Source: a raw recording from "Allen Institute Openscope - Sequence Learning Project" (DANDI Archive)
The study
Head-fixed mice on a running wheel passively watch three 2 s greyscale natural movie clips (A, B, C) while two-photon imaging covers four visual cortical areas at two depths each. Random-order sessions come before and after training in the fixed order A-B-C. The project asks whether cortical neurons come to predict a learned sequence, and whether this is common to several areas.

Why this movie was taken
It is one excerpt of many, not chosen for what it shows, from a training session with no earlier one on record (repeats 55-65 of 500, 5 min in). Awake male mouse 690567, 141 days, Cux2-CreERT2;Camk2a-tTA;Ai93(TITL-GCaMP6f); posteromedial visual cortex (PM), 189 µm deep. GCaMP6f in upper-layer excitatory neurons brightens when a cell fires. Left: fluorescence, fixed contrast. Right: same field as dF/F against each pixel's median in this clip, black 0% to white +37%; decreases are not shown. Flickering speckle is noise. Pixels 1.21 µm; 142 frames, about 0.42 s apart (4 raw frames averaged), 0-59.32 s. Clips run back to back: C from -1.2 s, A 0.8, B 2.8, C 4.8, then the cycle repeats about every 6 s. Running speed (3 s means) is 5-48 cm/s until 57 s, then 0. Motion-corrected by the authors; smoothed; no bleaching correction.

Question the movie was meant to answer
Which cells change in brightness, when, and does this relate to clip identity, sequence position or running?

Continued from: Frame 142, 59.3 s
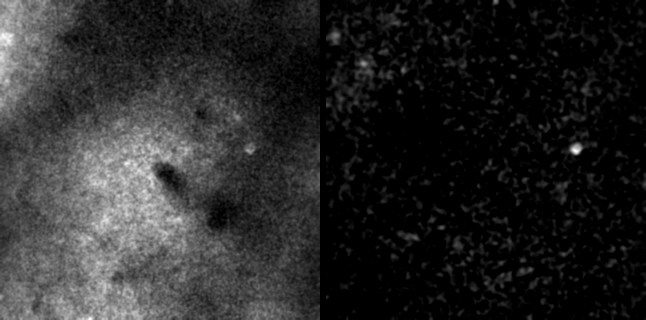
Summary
Upper-layer excitatory neurons in PM fire sparsely and briefly, and many fire at the same moment of the A-B-C cycle on pass after pass. Each burst lets calcium enter and GCaMP6f brighten, and most cells are back near baseline within about 0.4-0.8 s. A neuron beside the central vessel fired about 1-1.3 s into C on all ten passes that reached that phase (first at 0.0 s). Another fired in the last 0.4 s of B on seven of ten passes, including 52.6 s. A rimmed edge cell fired 0.5-1.2 s into A on eight of ten, and other A cells joined in changing combinations (1.7, 7.6, 19.8, 49.6 s shared members; 37.9 s was largely different). C's opening recruited one pair at 17.2, 23.1 and 35.3 s, with one of them leading at 41.2 and 59.3 s, and a different pair at 29.0 and 53.0 s. Firing was richest in C and mid-A and sparse through most of B, though several cells fired together at 51.3 s. Some strong events, such as the late-C group at 18.9 s, did not recur as a group. The mouse stopped near 57 s; no clear cell fired from 58.1 to 58.9 s, then the early-C cell fired at 59.3 s.

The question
The movie answers most of it. The same cells return at the same clip phase: activity patterns from different cycles resemble each other at matched phase (mean r about 0.18) and hardly at all a second or more apart (about 0.01). The fixed order cannot separate clip identity from sequence position. In a random-order recording of the same mouse a week later, 20 µm shallower, a cell at the position of a mid-A neuron fired in mid-A on all seven A presentations, and one at the position of a mid-to-late-C neuron brightened, strongly or weakly, on all eleven Cs, whatever clip came before. This favours clip content as the drive for those cells, though they were matched by position only. Late-B firing just before C is equally explained by a late-B scene, so anticipation is not shown. Faster running did not raise the number of active cells; one stop cannot establish the effect of stopping.

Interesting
1. C's opening engages alternative groups. The neuron leading at 17.2, 23.1, 35.3, 41.2 and 59.3 s did so at mean running speeds of 0-30 cm/s; the two cells of 29.0 and 53.0 s, and the one that returned strongly at 47.1 s, at 34-48 cm/s. Running state, gaze or a small depth shift might select the group. Confidence is low to moderate, from eight passes chosen after the fact. Eye position, pupil, running and axial motion across all 500 repeats would test this.

2. Fewer cells were active when the mouse ran faster (rank correlation about -0.6 over twenty 3 s windows, after removing clip phase). Other two-photon work finds that PM activity often falls with running speed during visual stimulation (PMC8967903). Confidence is low to moderate for one minute. Longer recordings with segmented traces would settle it.

3. Thin streaks leave some active somata in the same direction on repeated bursts: the mid-C cell at 48.0 and 53.9 s, and its vessel-side neighbour at 24.8 and 31.1 s. Dendrites filled with calcium by back-propagating spikes would do this; a neighbouring process could mimic it. Confidence is moderate. Faster, higher-magnification imaging with a structural label would show whether soma and streak are continuous.

